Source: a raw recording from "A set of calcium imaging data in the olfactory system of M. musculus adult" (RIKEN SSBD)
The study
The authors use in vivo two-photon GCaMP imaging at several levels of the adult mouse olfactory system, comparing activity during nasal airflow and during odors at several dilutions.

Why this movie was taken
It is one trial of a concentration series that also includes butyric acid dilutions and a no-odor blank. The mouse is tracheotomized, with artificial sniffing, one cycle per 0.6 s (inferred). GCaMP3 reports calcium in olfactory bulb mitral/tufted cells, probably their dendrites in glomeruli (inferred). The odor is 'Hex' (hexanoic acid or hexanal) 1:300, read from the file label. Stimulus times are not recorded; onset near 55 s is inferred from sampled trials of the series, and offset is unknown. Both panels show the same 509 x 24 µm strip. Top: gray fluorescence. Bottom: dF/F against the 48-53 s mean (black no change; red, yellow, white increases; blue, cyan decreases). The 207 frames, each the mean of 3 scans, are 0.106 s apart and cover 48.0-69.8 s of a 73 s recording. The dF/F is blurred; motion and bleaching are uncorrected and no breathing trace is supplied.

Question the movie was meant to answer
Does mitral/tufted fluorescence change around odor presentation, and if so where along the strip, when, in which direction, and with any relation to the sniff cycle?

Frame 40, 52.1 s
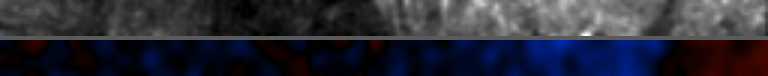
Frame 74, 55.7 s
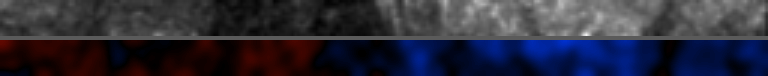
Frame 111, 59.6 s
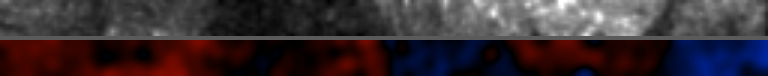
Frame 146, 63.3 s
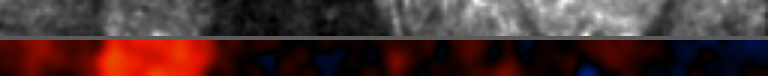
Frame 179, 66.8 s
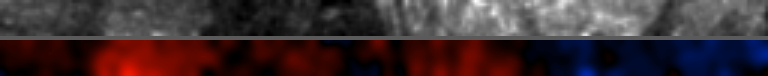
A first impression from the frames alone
A focal rise in the far-end tissue is present before the presumed offset burst. Seen: a local spot of increased signal is already distinct at 59.7 s and again at 60.4 and 61.0 s, at the same place that becomes the brightest part of the far-end burst at 61.7 s. The earlier notes start this excitation near 61 s and favor an offset response. Inference: the far-end response may be a slow recruitment during odor that starts in a few dendrites or one juxtaglomerular cell and then spreads through the domain, rather than a pure offset response. Slow drift or noise in moderately labelled tissue could mimic the precursor.

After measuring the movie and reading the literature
Early bright spot matches its pre-odor level
A small bright spot at one end of a mouse olfactory bulb strip appears about a second before a larger burst of activity, but it was about as bright before the odor came on, so this one trial does not show that the burst starts there, although the spot does recover sooner than its surroundings from a dip early in the odor.

The missing tests come first: pulse length was not varied, valve times and depth reference are absent, and this odor has one trial. The cause of the burst therefore cannot be settled here.

The left end of the strip is a moderately labelled domain, probably mitral/tufted dendrites of one glomerulus (inferred), that brightens at about 61-63 s. The first reader saw a spot inside it at 59.7, 60.4 and 61.0 s and proposed that the burst is seeded there. The spot is visible in two of those three frames, where the burst is later brightest. The frames are about one 0.6 s sniff apart, so successive sniff peaks were sampled.

The spot is not new at that time. Before the presumed odor onset the same pattern is present (map correlation 0.92 with the burst), with similar sniff peaks (16 and 15% against 17 and 15%) and a similar excess over its surround (3.05 against 3.35 points). Allowing for its higher gain, the remaining excess is 0 to 2 points, inside the movie's own pre-odor range in all five fits. The spot has the highest baseline and is more variable than its surround in 5 of 5 movies; its gain is above one in 4 of 5, not in Bua100.

Three measurements go the other way. Frame 112 is higher, relative to its surround, than all 67 pre-odor frames. With the blank's gain, the excess is above the blank's range. And from its early-odor trough the focus completes 33% of its rise by 59.4-60.6 s against 16% for the surround, a change beyond the blank's range. The direction is the same in 3 of 3 butyric trials, beyond the blank's range in one. This may be an earlier recovery of one patch, or a small change of focus.

The left domain bursts near odor end in 4 of 4 odor trials and not in a sustained way in the one blank; a visible-strength precursor is absent in the other 3 odor trials. In butyric trials the burst starts as odor-excited glomeruli decline, which favours an offset response. OFF responses are known in about 2% of responding glomerular regions (PMC3578271), and slow facilitating glutamate signals are described in PMC8059884.

Processing could contribute: three-scan averaging, a 4 µm blur, no offset subtraction or motion correction, and sparse frame sheets all favour a bright patch standing out at sniff peaks. Averaging does not by itself explain the different recovery times. The source paper was not found. All statements concern one domain in one mouse and five movies.

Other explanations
(a) Selective early recovery or recruitment of the focus during odor, followed by the domain: about 15%. For: 33 vs 16% of the trough-to-burst rise, beyond the blank range; same direction in 4 of 4 odor trials. Against: it only returns to its pre-odor level; the change exceeds the blank range in 2 of 4 odor trials; no frame-scale lead (correlation peaks at zero lag).
(b) Slow whole-domain ramp without a seed: can coexist with the main reading. For: surround 2% at 57 s to 8% at 60.9 s; 0 to 3% in Bua300. Against: pre-odor bump 4-5% in this trial and 5% at 55.5 s in the blank.
(c) Small focal-plane shift: about 10%. For: structural correlation falls after onset, and a plane change could dim and restore a focus. Against: no lateral shift then; signal is sniff-modulated; correlation also reaches 0.95 in the blank.
(d) Noise, or spill from the neighbouring block: about 5%. Against: pattern repeats in place, and the edge facing the block rises least. Noise may still explain frame 112 alone.

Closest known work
Nearest opened: PMC3578271 (passages), two-photon calcium imaging of mouse bulb juxtaglomerular neurons and glomerular regions. OFF responses in 3% of responding cells and 2% of responding glomerular regions, latency shifting with pulse length; rebound at offset in 4 of 7 inhibited neurons. Same: transient excitation at odor end. Differs: synthetic dyes, mostly cell bodies, 2 s pulses. Left as new: only an unproven earlier recovery of one part of a domain before the burst; not found in the passages read.
PMC8059884 (passages): glutamate imaging on mitral/tufted dendrites with slow 'facilitating' rises, hexanoic acid cited as an example. Same: slow rise during odor. Differs: glutamate input; no within-glomerulus seed in the passages read.
PMC6597857 (search abstract only, not opened): artificial inhalation and two-photon imaging of mitral/tufted cells.

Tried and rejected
Withdrawn after a check: the statements that the focus has zero excess and does not lead. Zero excess (0.04) depends on the 48-55 s gain; equal burst fractions (46 vs 44%) are measured from the 48-53 s baseline and hide the trough. The injection in a check only adds a constant to a mean, so it shows the size that would exceed the null, not an independent validation.
Tile-by-tile excess at 59.4-61 s: largest +1.5 points near x 58-63, not centred on the focus, and smaller than deviations in Bua100 (to -4.8). Registration in butyric trials is dominated by activity and unusable during odor. The 3-SD burst onset was not used because drift sets the threshold at 9%. The right-domain crossing times and Bua8100 fixed-threshold off time in a check are defective (filter edge, sniff trough). Gray-panel dF/F puts the focus at 19.7% at 53-55 s and 25.8% at 59.4-61 s, with surrounds 14.1 and 12.2% rising to 18.8 and 18.0%; the display offset inflates these values.

